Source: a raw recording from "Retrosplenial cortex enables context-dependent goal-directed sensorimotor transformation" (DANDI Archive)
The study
Thirsty head-fixed mice learn to lick for water within 1 s of a 3 ms single-whisker deflection, but only during one of two background noises, alternating every 20 trials; licking after a 10 ms tone is always rewarded. The authors ask how context changes cortical activity flow from sensation to movement.

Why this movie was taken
It is one of many control recordings, made to gauge brightness changes that are not calcium. The marker is GFP (line inferred), so changes reflect blood, movement or stray light. The awake mouse's left dorsal cortex is filmed through the skull; single cells are not resolved. One dF/F panel: black -5.3%, white +6.4%, relative to each pixel's 25th percentile in the clip; no haemodynamic, motion or bleaching correction was applied for this clip. Anterior is right, lateral up, midline along the bottom; the top right corner is outside the brain. The 200 frames cover 0-29.85 s, each averaging 15 raw frames (about 0.15 s), lightly smoothed and enlarged 2x; stated pixel size 27.8 µm. Brown noise plays (whisker not rewarded). Logged: whisker deflections at 2.9 and 13.0 s, no lick response; tone at 22.0 s, first lick about 22.4 s, water. Other movements are not listed.

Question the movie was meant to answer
Without a calcium sensor, does brightness change, where and when, and is any change related to the whisker, tone or licking events?

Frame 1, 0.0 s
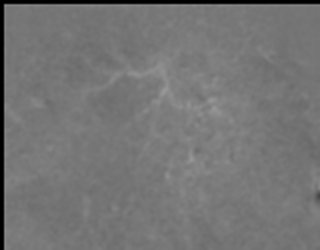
The left dorsal cortex of an awake mouse is seen here through the skull, with GFP filling labelled cells and pial vessels running over them. GFP does not report calcium, so spiking cannot directly change its fluorescence. Haemoglobin, however, absorbs both excitation and emitted light, so added blood darkens the signal and constriction brightens it. From other work, widefield GFP signals change at locomotion onset (PMC12119086), and cortical arterioles begin to dilate about 0.6 s after locomotion starts (PMC7556878). The clip tests whether such changes follow two unrewarded whisker deflections, or the later tone, licking and water.

No logged event has happened yet. The parenchyma sits close to its low reference level and is nearly uniform, while a branching vessel in lateral-central cortex stands out as about 1% brighter. Its branches spreading medially and posteriorly suggest a middle cerebral artery tree. Because each pixel is compared with its own 25th percentile, these vessel pixels probably hold less blood now than at some other times in the clip, as expected if the artery is relatively constricted. A small brain displacement could contribute, especially at the paired bright and dark spots farther anterior; one frame cannot separate the two.

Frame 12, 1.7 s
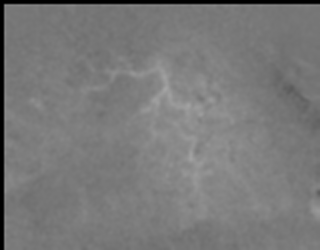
A brief, spontaneous brightening crosses the lateral-central and posterior cortex before any logged stimulus. The parenchyma is near its reference level at 0.3 s, clearly brighter by 0.6 s, and mostly back by 1.4 s; the lateral artery tree brightens with it, while the tissue near the midline and the anterolateral edge change much less. GFP cannot be reporting spikes, so less haemoglobin in the light path is a plausible source. That rise, within about 0.3 s, is faster than the arteriolar constriction known from other work, so a movement that pressed or shifted the brain and briefly displaced blood seems likelier. Stray light is less favoured by the regional pattern but not excluded.

By 1.7 s a more medial, anterior branch stands out better than at the start, and a dark streak marks the anterolateral margin. That streak and the changing bright-dark pair at the anterior edge probably reflect small displacement.

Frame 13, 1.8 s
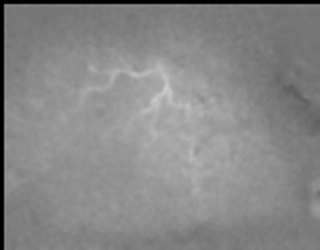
The cortex brightens again, still about a second before the first whisker deflection, so this second rise cannot be a whisker response. Within one 0.15 s step the lateral-central and posterior parenchyma gains roughly 1%, while the midline strip and the anterolateral margin change much less, the same regional pattern as the rise at 0.6 s. The artery tree brightens with the tissue and stands out a little more, and a small posterolateral branch becomes distinct.

The branches keep their positions, which argues against a large sideways slide of the brain. A rapid fall in blood within the light path fits better, too abrupt for arteriolar constriction alone. Pressure on the brain from a movement or breath could expel blood. The heartbeat is an unlikely source: a mouse heart beats about ten times a second, so each frame averages more than one beat. Changing illumination or focus remains possible. Without physiological or movement traces, these cannot be separated, but sizeable GFP changes clearly occur without any logged event.

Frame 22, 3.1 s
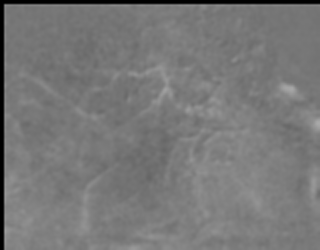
The cortex loses its brightening before the whisker moves, so the main change here is not a whisker response. After a slight further rise by 2.1 s, the parenchyma dims, most steeply between 2.4 and 3.0 s. It ends near reference, with the darkest patch just medial to the artery tree. The tree fades too, consistent with blood refilling artery and tissue, possibly as arterioles dilate.

A body movement probably starts around 2.2 s: paired bright and dark edges appear along the anterolateral vessels, then fine relief spreads over lateral-anterior cortex, as expected if the brain shifts slightly. By 2.7 s, long, straighter vessels brighten posteriorly and toward the midline, even as the tissue dims. These are probably veins losing blood under pressure or being displaced.

The whisker deflection at 2.9 s falls within this decline. By 3.1 s a whisker-evoked blood response would barely have begun, and no separate local response is distinguishable.

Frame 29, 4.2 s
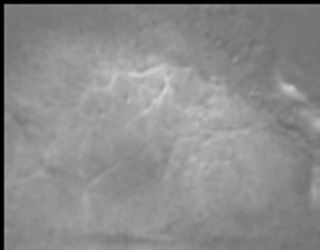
The cortex brightens broadly again, about 0.7 s after the whisker deflection, but the response is not localised as whisker-evoked blood flow should be. Until 3.5 s the tissue stays dim while a patch medial to the artery tree darkens against its surroundings. The patch was only faint at 3.1 s and does most of its deepening after the deflection, so timing alone does not exclude the whisker. Its place argues more strongly against it: the patch lies medial to whisker somatosensory cortex on the approximate atlas, and the whisker area itself does not darken with it. Then lateral-central, posterior and anterior parenchyma gain about 1% within one 0.15 s step and keep rising to 4.2 s, while the patch stays relatively dark, suggesting it retains more blood.

The artery tree brightens with the tissue, as in the rises at 0.6 and 1.8 s. The abrupt step again favours blood displaced by movement, though slower arterial constriction may add to the later rise. The anterolateral vessel edges change at 3.9 s and the fine lateral-anterior relief returns by 4.2 s, supporting a brain shift. The deflection could have prompted a movement, but earlier spontaneous rises make coincidence equally possible.

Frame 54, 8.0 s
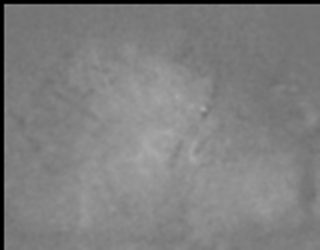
The cortex stays bright in two waves before it partly dims, with no logged event in this interval. Lateral-central parenchyma peaks near 4.5 s, sags by less than 1%, then rises again to nearly 3% above reference at about 6.5 s. It drops by about 1% in some 0.3 s around 7.0 s and then holds a plateau, so central cortex is still about 1.5% bright at 8.0 s.

Artery and vein part company early in this period. The lateral artery tree fades into the tissue between 4.5 and 5.7 s, while the vessel running toward the posterior midline, probably a vein, lights up between 4.4 and 5.1 s. From other work, large veins draining to the sagittal sinus lose blood soon after locomotion starts, before the arteries fill (PMC11931294). A movement response of that kind would fit both vessels. The anterolateral edge and fine relief return briefly near 5.0 s, so small brain shifts could also contribute.

The dark patch medial to the tree persists to 6.0 s and then disappears within the second rise. Its lifetime overlaps a whisker-evoked blood response, but its place outside whisker cortex makes that unlikely. A paired dark and bright vessel edge sharpens in central cortex by 6.8–7.4 s, probably from slight displacement or a calibre change.

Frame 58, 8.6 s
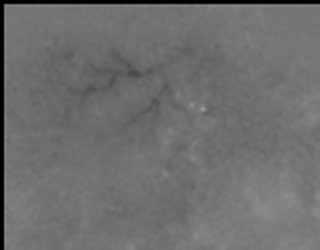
The lateral artery tree now fills with blood beyond its reference level, most likely because its arterioles are dilating. The branches that were bright at the start were barely distinguishable at 8.0 s. They emerge dark by 8.2 s and deepen steadily to 8.6 s, their darkest stretches reaching 1–2% below reference. Uniform dimming of the light would not single out the branches, and their fixed positions argue against a large sideways shift. This reversal strengthens the earlier reading that the bright tree was constricted or held less blood.

The whole cortex dims with it. Lateral-central parenchyma loses nearly 2% over the same 0.6 s and anteromedial cortex about 1%, ending slightly brighter than the rest. Blood volume therefore probably rises widely, and most in the tree's own territory. The central paired vessel edge also fades, so a small brain movement may contribute.

More than five seconds after the whisker deflection and with no new logged event, spontaneous activity, arousal or an unlisted movement is a likelier trigger than the whisker.

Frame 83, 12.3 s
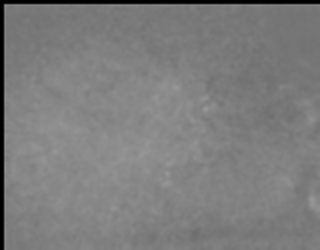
The lateral artery tree returns toward its reference blood level, but in a halting way rather than as one smooth recovery. Its dark branches lighten slightly by 9.0 s, darken again from 9.3 to 9.6 s, and then nearly vanish by 9.9 s as the whole cortex gains about 1% in two frames. The second darkening suggests that dilation continued or recurred. The final loss is as abrupt as the earlier steps, so pressure or movement probably acts on top of changing vessel tone.

Recovery is uneven. As the posterior and medial parenchyma stays bright, a diffuse dark patch forms between the tree's anterior branches by 10.5 s. Another brief rise at 10.8 s leaves the branches dark once more until about 11.1 s. Both patch and branches are gone by 11.7 s, when lateral-central and posterior cortex is clearly brighter, suggesting a broad loss of blood. By 12.3 s the brightening has eased slightly, more so anteriorly.

This patch lies more laterally than the one at 3–6 s, so it is probably a separate local filling; it arises without any logged event. The second deflection, at 13.0 s, will therefore arrive on a raised and still shifting baseline.

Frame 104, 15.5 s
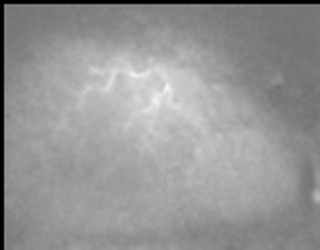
A brief brain movement follows the second whisker deflection, on a cortex that was already brightening beforehand. Lateral tissue rises at 12.8–12.9 s, ahead of the deflection, then starts to dim. The anterolateral vessels flare in the frame that begins just after 13.0 s. By 13.2 s the midline, anteromedial cortex and the vessel draining to the posterior midline brighten by 1–2%, even as lateral tissue dims. Fine relief follows at 13.3 s, and all these signs fade by 14.4 s. Because the flare was absent at 12.9 s, the deflection may have triggered the movement, perhaps as a startle or a withheld lick; one instance cannot rule out coincidence.

As the movement subsides, a diffuse dark patch deepens medial to the artery tree, about 1% below reference at 14.4 s. The delay would suit hyperaemia, but the patch again lies medial to whisker somatosensory cortex, which stays near its reference level. Movement- or arousal-linked filling is therefore likelier than a whisker-evoked response.

From 14.9 s the tree and tissue brighten together, with more than 1% gained in one step at 15.1 s, and lateral cortex is over 3% bright by 15.5 s. That step favours displaced blood; arteriolar constriction may add to the slower part.

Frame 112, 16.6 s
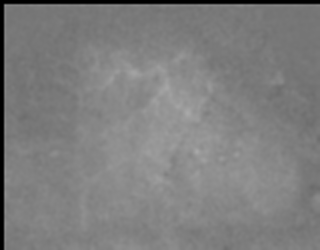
Blood returns to the lateral artery tree and surrounding cortex over about a second, ending the low-blood state that had just developed. Tree and tissue brighten slightly further to 15.6 s, then fall together from about 15.8 s at a steady pace, so that lateral-central parenchyma has lost nearly 3% by 16.6 s. The tree fades relative to its surroundings as well. A smooth fall of this kind suits arterioles relaxing after constriction better than the abrupt steps do, although pressure could contribute.

A thin vessel edge along the anterolateral cortex at 15.9 s and a straight posterior-medial vessel become visible as the tissue dims. No widespread relief appears, so a large brain shift is unlikely. Unlike at 8.6 s, the branches never turn dark; they remain slightly brighter than the tissue at 16.6 s while posterior and lateral tissue stays dim, so the tree is probably not overfilled.

The fall begins nearly 3 s after the second deflection and no new event is logged, so a direct whisker response is unlikely.

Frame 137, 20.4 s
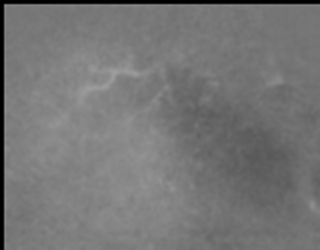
Blood volume now rises regionally, in a band from just anterior to the lateral artery tree into anteromedial cortex, while posterior cortex stays at or above its reference level. Tree and tissue first brighten to a peak at 17.1 s, then dim broadly by 17.9 s. A dark patch emerges beside the tree's anterior branches at 18.6 s and extends anteromedially by 19.2 s. Between 19.5 and 19.7 s the whole cortex brightens by nearly 1%, most around the tree, largely masking the band. The band returns by 20.4 s, now deepest anteromedially and weaker beside the tree, so the centre of the filling has moved forward.

This regional pattern cannot come from uniform lamp drift. It probably reflects a slow local filling, as arterioles dilate, beneath faster and wider pressure- or movement-linked swings. The anterior vessel edge reverses contrast at 19.8 s, so brain displacement also contributes.

The band overlies the approximate tongue and jaw sensory and motor areas and anterolateral motor cortex, so unlisted face or mouth movement, or arousal, could drive it. It starts over five seconds after the whisker deflection and precedes the 22.0 s tone, so neither explains it well.

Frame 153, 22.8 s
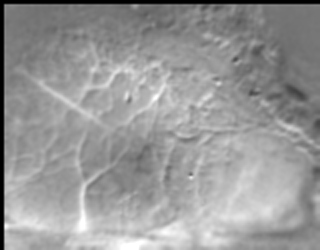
The brain and its vessels shift sharply as the mouse responds to the tone and starts to lick, the strongest change so far. The cortex dims until 21.9 s. In the frame that begins just after the tone, anteromedial cortex gains about 1% and the midline-draining vessel reappears bright. By 22.2 s anteromedial cortex, the midline and this vessel are 2–3% bright, still ahead of the first logged lick. The response thus begins within about 0.2 s of the tone, probably as face and jaw movement before the tongue reaches the spout.

By 22.4 s relief covers lateral-anterior cortex and another straight, probably venous, vessel lights up with the artery tree; all deepen by 22.8 s, when bright-dark pairs line many vessels. Such speed is too fast for arteriolar control. Chewing and licking are strong drivers of brain movement (PMC12119086), and large draining veins lose blood early after locomotion onset (PMC11931294), so displacement and venous emptying both fit. In calcium-sensor mice, the anteromedial brightening could pass for motor-cortex activation.

A smaller movement probably preceded the tone: the anterolateral edge flares at 21.1 s, the midline vessel brightens at 21.3 s and relief appears by 21.6 s. The dark anteromedial band had largely gone by 20.9 s, so slow arteriolar filling alone explains it poorly.

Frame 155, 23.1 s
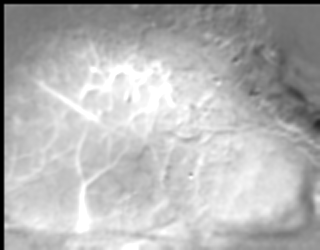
The lateral cortex and its artery tree rapidly lose blood from the light path about 0.4–0.7 s after the first lick. The gain begins by 22.8 s and grows with each frame, so lateral-central parenchyma rises by roughly 3–4% between 22.7 and 23.1 s, about half of it in the last step. The tree reaches the top of the display range, so its full change is hidden. Anteromedial cortex also gains about 2–3% but slows in the last step, and the midline changes little, which does not fit a uniform lamp change.

The bright-dark vessel pairs barely change, suggesting that the brain stays displaced while a second process, strongest in lateral cortex, begins. The spatial pattern resembles the rises at 0.6, 1.8 and 4.2 s, but is larger. Arousal-linked constriction may contribute; the abruptness still favours pressure or movement during licking or swallowing. Activity-evoked hyperaemia should darken the tissue, so it is not dominating here. In a calcium-sensor mouse, this rise could mimic lateral sensory activation.

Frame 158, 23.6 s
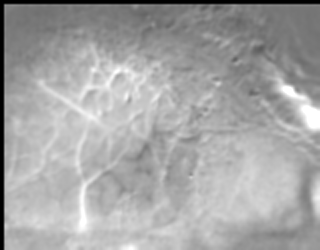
The blood that left the lateral artery tree returns within about half a second, so the post-lick brightening was brief. Tree and tissue brighten further to 23.3 s, near or above the display ceiling. Lateral-central and anteromedial cortex then each fall by about 2% by 23.6 s, and the tissue just anterior to the tree by nearly 3%. This rapid, broad reversal weakens arousal-linked constriction as the cause of the brightening and favours pressure or displacement during licking or swallowing. The midline-draining vessel, probably a vein, stays bright and stands out more as the tissue dims, so the vein refills less than the tree.

The brain probably changes position during the fall: vessel relief softens at 23.4 s, then sharpens, while the anterolateral margin turns from dark to intensely bright. Many interior bright-dark pairs keep their polarity, so the whole brain has not simply reversed; tissue or stray light at the margin may move separately.

A dark patch medial to the tree becomes clearer at 23.6 s. Hyperaemia about 1.2 s after licking began is possible, but the wider dimming prevents separating it from movement.

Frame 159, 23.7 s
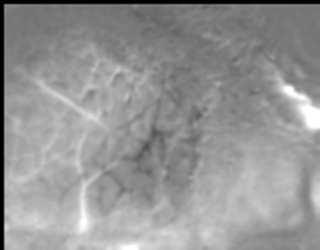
The artery tree's medial and anterior branches now appear to fill with blood. Within this 0.15 s step, several branches switch from brighter than their surroundings to dark, the deepest falling 1–2% below reference, while lateral-central parenchyma loses another 1–2%. The dark patch medial to the tree sharpens into branching lines, so at least part of it is probably vascular blood rather than only a diffuse tissue change.

Veins and arteries still differ: the midline-draining vessel and the straight posterior-lateral vessel stay bright. Anteromedial cortex also dims by about 1%, so blood or position changes widely, but the midline and the intense anterolateral margin change little and the tree's main branches lose more than 2%, which lamp drift cannot explain.

This step is too fast for arteriolar dilation alone. As licking pressure or displacement eases, as the weaker bright-dark vessel pairs suggest, it may expose a slower dilation already under way. About 1.3 s after the first lick, lick- or arousal-linked hyperaemia becomes more plausible, but only persistence of the dark branches would support it over another passing shift.

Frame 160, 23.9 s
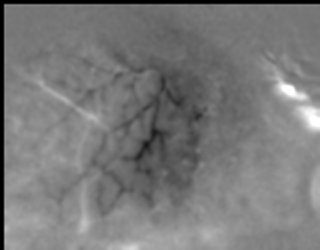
The whole lateral artery tree is now engorged with blood, most likely because arterioles that had already dilated are no longer masked by displacement. The dark branches seen at 23.7 s persist and deepen, the darkest reaching roughly 4% below reference. The lateral stem and posterior branches turn dark too, and the tissue between the anterior branches loses another 2%. This is the tree that filled at 8.6 s, but the filling is now deeper. Anteromedial cortex and the midline dim by almost as much as the tissue, though they started brighter and stay above reference, so the fall is not confined to arterial territory.

The brain probably settles towards its resting position at the same time: bright-dark vessel relief nearly disappears from lateral cortex, and the midline-draining vessel, probably a vein, dims as its blood returns. The anterolateral margin stays intensely bright, so settling may be incomplete there.

Dark branches without relief fit dilation better than another shift, which strengthens lick- or arousal-linked hyperaemia about 1.5 s after the first lick. The broad share of this step is too fast for dilation and probably reflects refilling as pressure eases. One further 0.15 s step is still short evidence of persistence.

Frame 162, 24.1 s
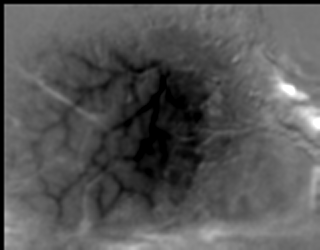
The lateral artery tree fills further with blood, and the surrounding tissue now fills with it. The dark branches persist and deepen at both steps, with the main trunks passing the display floor (-5.3%), so their full depth is hidden and their apparent thickening cannot be read as calibre. Finer posterior branches emerge dark, and lateral-central parenchyma falls by roughly 2–3%, most steeply just anterior to the trunks. Persistence at fixed positions since 23.7 s strengthens lick- or arousal-linked dilation, now about 1.7 s after the first lick.

Dilation is probably not acting alone. Fine relief and bright vessel edges return across anterior cortex at 24.0 s as the darkening accelerates, so another movement may be pushing blood in or displacing the brain; the settling I inferred at 23.9 s did not continue. The two straight, probably venous, vessels dim but stay brighter than the tissue, and the midline stays bright, so this is not uniform light loss. In a calcium-sensor mouse, this could mimic suppression of lateral sensory cortex after licking.

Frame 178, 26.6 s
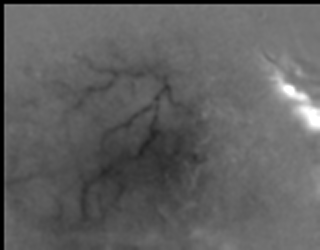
The lateral artery tree and surrounding cortex reach their deepest blood filling about 2–3 s after the first lick, then recover part-way. The dark patch merges with the trunks from 24.3 s, its depth hidden below the display floor. Between 24.6 and 24.9 s the brain probably settles, since vessel relief and midline brightening fade, yet the darkness persists and spreads posteriorly by 25.4 s. This outlasting of displacement is the clip's strongest support for lick-, reward- or arousal-linked hyperaemia, although the movement itself cannot be separated as a trigger.

Lateral-central cortex brightens fastest from 25.4 to 25.8 s, then more gradually to 26.6 s, when it is still about 1% below reference and the patch medial to the tree nearly 3% below. Constriction back toward resting tone probably contributes, with pressure perhaps adding to the first step. The midline-draining vessel, bright at 24.6 s, loses its contrast by about 25.0 s and is dark by 26.6 s as arterial branches fade. In other work, such veins first lose blood at movement onset and only later exceed their resting blood level (PMC11931294), so delayed venous filling fits, though repositioning could contribute.

The anterolateral margin stays intensely bright without relief, so it was a poor guide to brain settling at 23.9 s.

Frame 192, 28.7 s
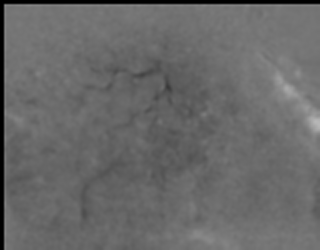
The lick-associated blood filling drains away over about a second, and the lateral cortex is back near reference roughly 5 s after the first lick. The dark patch medial to the artery tree fades progressively from 26.6 s and has nearly gone by 27.6 s, while the tree's medial branches thin and weaken at fixed positions. This graded recovery, without widespread vessel relief, suits arterioles returning from dilation better than the abrupt step after 25.4 s did. It is incomplete: the lateral stem stays dark, branches deepen slightly at 27.9 s, and a faint darkening lingers just anterior to the stem at 28.7 s.

The vessel running toward the posterior midline stays dark after the patch clears, consistent with slower venous emptying, though displacement could also hold it dark.

The anterolateral margin loses most of its brightness between 27.9 and 28.4 s, with fine relief appearing beside the tree but no matching change in tissue blood. Movement or stray light probably governs this edge, independently of the hyperaemia.

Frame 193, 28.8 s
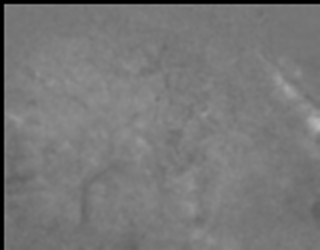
The lateral artery tree abruptly loses its remaining excess blood signal, more than 6 s after the first lick and with no new logged event. Within this single 0.15 s step, its dark stem and branches gain nearly 2% and almost blend into the tissue, while parenchyma brightens by about 1% across lateral-central, posterior and anteromedial cortex.

The change is widespread but strongest in arterial territory. The vessel running toward the posterior midline, probably a vein, brightens only as much as the tissue around it and so still stands out dark. The anterolateral margin and the region beyond the brain hardly change, which does not fit a lamp change. No new widespread vessel relief appears, which makes a large brain shift unlikely. The step is too fast for constriction alone, and it resembles the sudden brightenings at 0.6 and 1.8 s. A brief pressure change or small movement that expels blood is the most plausible cause.

The branches I read at 28.7 s as incomplete recovery from dilation therefore probably included a fast component, so they are a poor measure of how long the lick-associated hyperaemia lasted.

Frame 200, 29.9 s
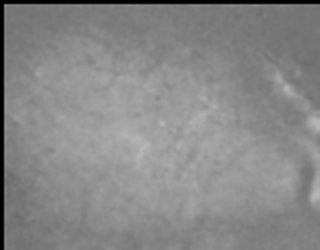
The cortex continues to lose blood from the light path, now across tissue and a probable vein as well as the artery tree, more than 7 s after the first lick and with no new logged event. Parenchyma brightens progressively by about 1.5% from 28.8 to 29.6 s, most in lateral-central cortex, then eases slightly by 29.9 s. The dark vessel running toward the posterior midline fades to about half its earlier contrast, as expected if the vein is emptying too.

The step at 28.8 s was therefore probably the start of a broader change. Arteriolar constriction after the hyperaemia could contribute, but a bright-dark pair appearing at the anteromedial edge by 29.4 s suggests displacement too.

So GFP brightness changes by several percent without calcium. In this clip, the strongest changes accompany licking and start within 0.2 s of the tone, before the first logged lick, so tone and movement cannot be separated. A movement follows the second whisker deflection but not clearly the first, and spontaneous swings recur throughout. One trial of each kind cannot establish cause.

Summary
GFP does not report calcium, so these brightness changes mainly reflect haemoglobin absorbing light, along with brain displacement and possibly stray light. The lateral artery tree, probably middle cerebral, is bright at 0 s, consistent with less blood, and fades by 8.0 s. It turns dark by 8.6 s, as expected if its arterioles dilate, and recovers abruptly at about 9.9 s. Broad tissue brightening and dimming recur from 0.6 s onward without logged events, some too abrupt for vessel tone alone. Around 18.6–20.4 s, a dark band spreads anteromedially while posterior cortex does not darken.

Just after the tone, by 22.1–22.2 s, anteromedial cortex, the midline and a midline-draining vessel brighten, before the first logged lick at about 22.4 s; vessel relief then suggests brain movement. Lateral cortex brightens to 23.3 s, then the tree darkens from 23.7 s and is deepest around 24.3–25.4 s. The darkness outlasts vessel relief, favouring hyperaemia. It largely recovers by 27.6 s, and tissue brightens broadly by 29.6 s. Pressure and vessel tone probably overlap throughout.

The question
Partly answered. Brightness clearly changes without a calcium sensor, by several percent, in the lateral artery tree, lateral-central and anteromedial cortex, and along midline and anterolateral vessels. Compare 0.0, 8.6, 20.4 and 23.9 s. The largest changes accompany licking: early venous and anteromedial brightening from 22.1 s, displacement at 22.4–22.8 s, brightening to 23.3 s, then darkening at 23.7–25.4 s. The onset within 0.2 s of the tone probably reflects movement, but tone, licking and water come too close together to separate. A similar brief movement starts within 0.2 s of the second whisker deflection; none clearly follows the first, and another appears at 21.1 s without an event. The later dark patches lie medial to whisker cortex, so no whisker-evoked blood response can be isolated.

In another recording from this mouse, the vein and midline brighten around all three first licks, including an unrewarded one without a stimulus. Clear darkening followed two of the three, so water and tone are not required. A second control mouse shows comparable bright-then-dark swings with no logged lick. Licking is thus a repeatable companion, not the only cause.

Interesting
1. The same arterial branches switch between bright and dark, with (23.9 s) and without (8.6 s) a logged event. This could be arousal-linked vasomotion. I am moderately confident that blood contributes, less so about the trigger. Imaging at haemoglobin-absorbing wavelengths, with pupil and face video, would test it.

2. Cortex over the approximate tongue, jaw and anterolateral motor areas darkens before the tone (18.6–20.4 s) while posterior cortex does not. Unlisted movement or arousal could drive regional filling; anticipation is speculative. Confidence is low because the band is gone by 20.9 s. Alignment to filmed movements and tone times across many trials, with calcium and haemoglobin imaged together, would separate these.

3. The midline-draining vessel brightens at movement onset (13.2, 21.3, 22.2 s), stays bright as the artery tree darkens (23.9 s), and remains dark after the medial patch clears (27.6 s). Large draining veins are known to lose blood early after locomotion starts and to fill later (PMC11931294), which would fit; displacement could still contribute. Confidence is moderate for the order, low for the mechanism. Motion-corrected lag analysis, with vessel identity and flow measured by two-photon imaging, would test it.

